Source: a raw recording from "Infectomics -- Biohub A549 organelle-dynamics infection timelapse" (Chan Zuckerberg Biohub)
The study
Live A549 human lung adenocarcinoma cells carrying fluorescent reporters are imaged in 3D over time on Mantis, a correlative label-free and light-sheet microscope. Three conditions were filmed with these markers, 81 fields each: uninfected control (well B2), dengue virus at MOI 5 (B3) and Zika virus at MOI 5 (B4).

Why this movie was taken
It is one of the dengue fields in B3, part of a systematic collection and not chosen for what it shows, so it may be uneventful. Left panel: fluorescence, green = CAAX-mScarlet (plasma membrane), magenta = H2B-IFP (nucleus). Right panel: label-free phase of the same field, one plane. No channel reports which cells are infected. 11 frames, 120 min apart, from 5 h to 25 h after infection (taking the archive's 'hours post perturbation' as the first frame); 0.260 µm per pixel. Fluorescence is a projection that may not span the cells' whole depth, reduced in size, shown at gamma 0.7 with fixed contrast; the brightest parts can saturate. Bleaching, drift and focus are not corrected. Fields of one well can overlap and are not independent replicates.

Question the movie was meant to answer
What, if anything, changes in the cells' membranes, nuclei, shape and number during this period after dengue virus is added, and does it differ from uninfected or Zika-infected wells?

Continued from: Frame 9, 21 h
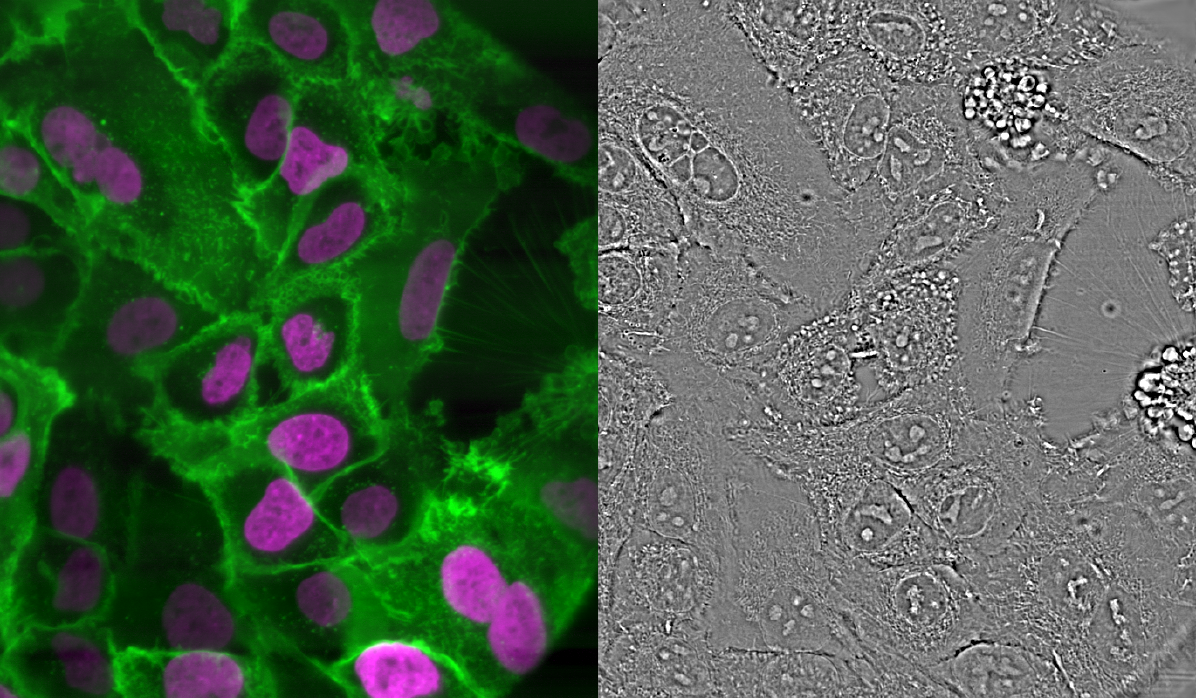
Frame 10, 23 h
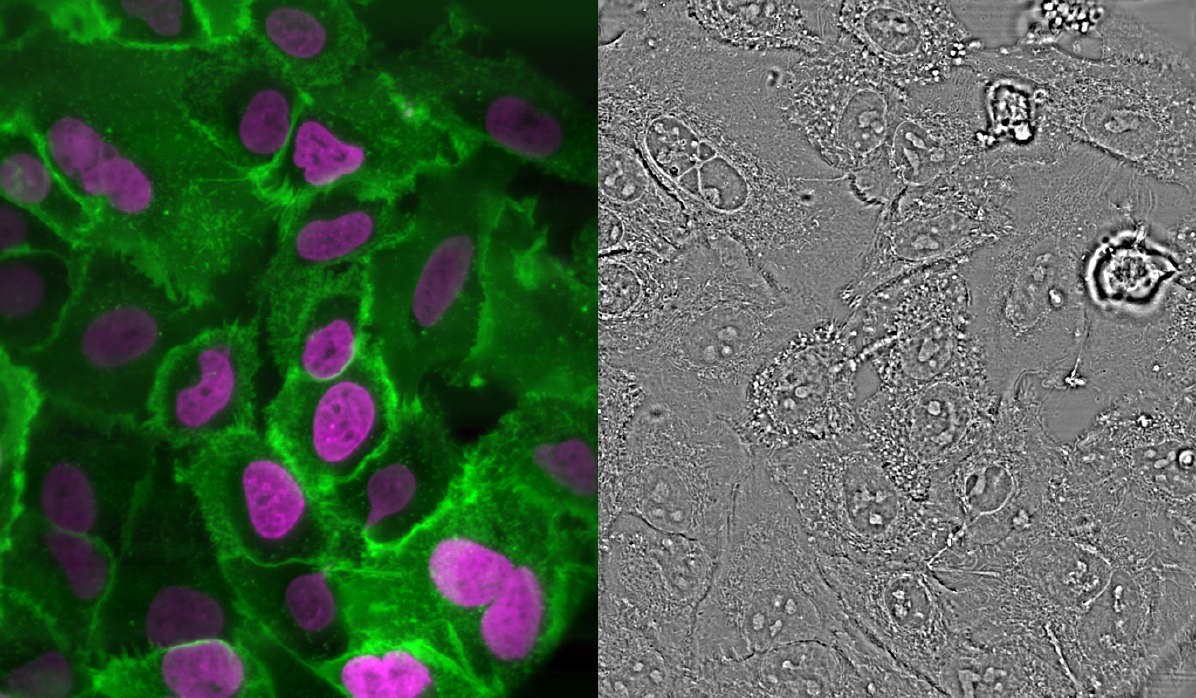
The surviving cells are repairing the sheet while the dying ones condense. The cell with the elongated nucleus has advanced its edge by roughly 10 µm, and a thin lamella, its own or an overlapping neighbour's, covers much of the newly bared space, so only a smaller hole remains. Loss of a neighbour's contact probably freed edges to protrude, as in wound closure. Cells above have covered the ground beneath the first dead cell.

That cell's bleb cluster has shrunk to a compact, refractile body with almost no H2B signal, and a second such body sits near the larger space, probably the remnant from the field edge. Both fit late apoptosis, though they may lie above the projected depth. A nucleus at the upper border has vanished and fresh blebs lie nearby: a third death is possible, but exit from the field or drifting debris is not excluded.

The chromatin bridge is now clear. The two sisters from the 11–13 h division have drawn to about 36 µm apart, their nuclei pulled into tails that point at each other and join by a fine H2B-positive thread. In other human cells, nuclei joined this way are under cytoskeletal tension (PMC12528419). The central daughters remain intact, one with a deeply bent nucleus, and the bright-H2B pair has parted. Death remains local and unassigned to dengue.

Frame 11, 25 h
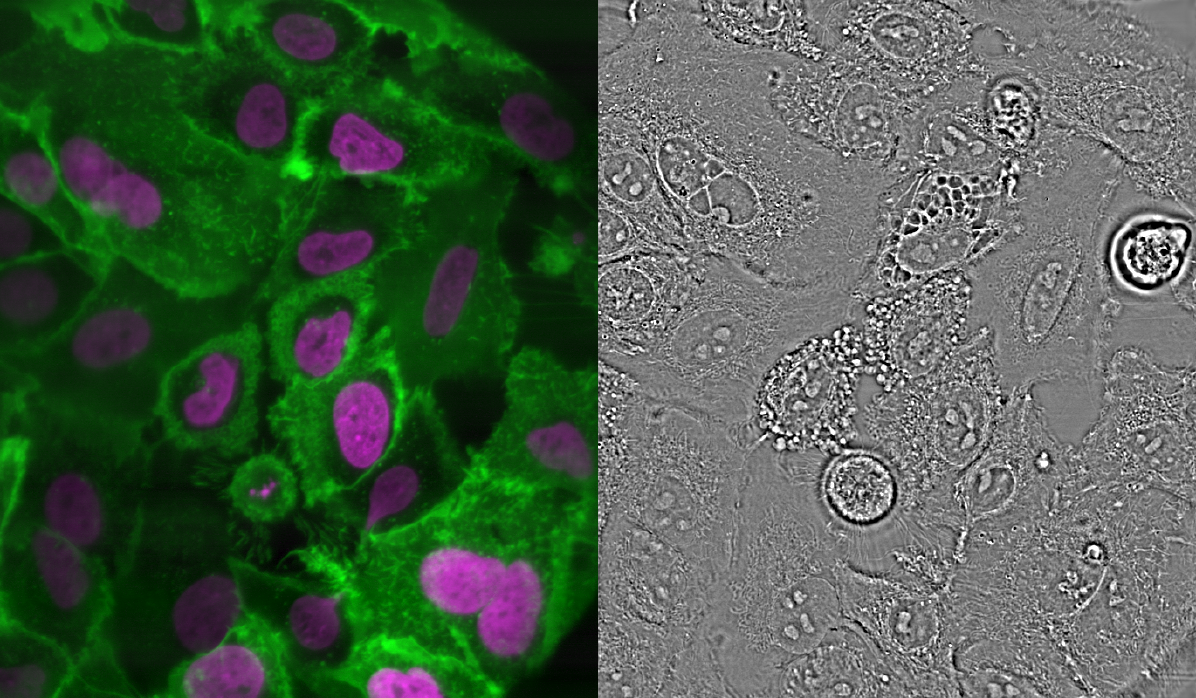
A cell in the centre has very probably entered mitosis. The bright-H2B cell, spread and in interphase at 23 h, is now a smooth sphere ringed by retraction fibres that keep its grip on the substrate. Its H2B has condensed into a small central cluster; much of the chromatin probably lies outside the projected depth, so the stage cannot be read. The unblebbed outline argues against apoptosis, but only later daughters would settle it.

The sister nuclei from the 11–13 h division are still joined by the H2B-positive thread, both drawn into tails, so this bridge has outlasted mitosis by about 12 h or more.

Other cells show a cytoplasmic change. One beside the upper sheet has filled with a honeycomb of vacuoles next to an intact, nucleolated nucleus, and the two central daughters carry coarser refractile vesicles or blebs. Swollen endosomes or ER are possible. Zika can induce ER-derived vacuoles (PMC6971992), but an uninfected field also has a cell with a smaller vacuole cluster at this time, so this remains unassigned.

Repair has partly reversed: the lamella has drawn back, rebaring ground, although the edge of the cell with the elongated nucleus has not. The dead remnants persist as compact bodies, one beside a speck of H2B. Division, local death and remodelling coexist at 25 h without proof of a dengue effect.

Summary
A549 cells hold their sheet together by attaching, protruding and dividing; neighbours advance when a space opens. CAAX-mScarlet reports their membranes and H2B-IFP their chromatin, but neither reports dengue. From 5 to 13 h the cells largely filled a gap by migration and probably four or five divisions: one seen as daughters at 7 h, one at the gap and probably one in the sheet at 9 h, and probably two neighbouring ones at 11 h. Of these last, one first appeared as coarse blebby bodies that became two intact cells. From 13 to 19 h cells retracted, respread and exchanged neighbours, so ruffling and granularity came and went. At 21 h one upper cell had probably died by apoptosis, leaving blebs with H2B fragments; another, apparently binucleate, had withdrawn, leaving retraction fibres and possibly a blebbing remnant, while a central cell had probably divided. From 21 to 25 h two sisters of the 11–13 h division stayed joined by an H2B-positive chromatin bridge. Neighbours covered part of the bared ground by 23 h, then partly retracted. At 25 h one cell had rounded, probably in mitosis, and others were vacuolated or coarsely granular.

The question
The movie shows partly what changes, and not whether dengue causes it. Membranes and shapes change throughout, mostly reversibly. Most nuclei stay intact and nucleolated; exceptions are the probable mitoses, the fragments at 21 h and the bridged pair. Nuclei in view rise from roughly 20 to roughly 30, through division (7, 9, 11, 21 h) and entry at the edges, while probable death removes some (21–23 h). Coarse, refractile texture in phase, which includes dead bodies, covers about 5% of this field at 17 h and 22% at 25 h. A Zika field rises similarly (7.5 to 18%) and also has blebbed bodies with H2B fragments at 21 h; three uninfected fields stay below 10% and show fewer such bodies, but a second dengue field reaches only 9%. This hints at later virus-linked damage and does not separate dengue from Zika. Few fields, chosen without blinding and with unequal density, cannot establish it; blinded counts across wells, treating fields as non-independent, plus an infection marker are needed.

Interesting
1. Two sister nuclei from the 11–13 h division stay joined by a thin H2B-positive thread at 21–25 h, each drawn into a tail, while moving from about 25 to 36 µm apart. I am confident of the thread and fairly sure it is a chromatin bridge. Bridges arise from fused chromosomes or unresolved DNA linkage (PMC10131833); A549 cells are cancer cells, so dengue need not be involved. Lamin, BAF and γH2AX staining, and bridge counts in control wells, would test it.

2. Honeycomb vacuoles fill one cell beside an intact nucleus at 25 h. They could be swollen endosomes, macropinosomes or dilated ER. A second dengue field also has honeycombed cytoplasm at 23–25 h, and one uninfected field a smaller vacuole cluster. I am confident of the vacuolation, not of its origin. Dextran uptake, LAMP1 and ER markers with dengue NS3 or double-stranded RNA staining would test it.

3. The giant cell stays in interphase for 20 h with two large nuclei or lobes and smaller H2B-positive compartments, probably micronuclei; the partitions in phase match these nuclear outlines. It could be polyploid after failed cytokinesis. It was already so at 5 h, and an uninfected field holds a very similar cell, so dengue is not needed to explain it. Lamin staining and DNA content would confirm it. The refractile bodies over it at 7–17 h may be vacuoles or a cell lying on top.

4. At 13 and 15 h a thin, beaded CAAX-positive thread runs between the cell with the elongated nucleus and the neighbour with two touching nuclei; it is gone by 17 h. It could be a cytokinetic bridge, a nanotube or a retraction fibre; I am unsure. Faster imaging with tubulin, actin and CEP55 would distinguish them.

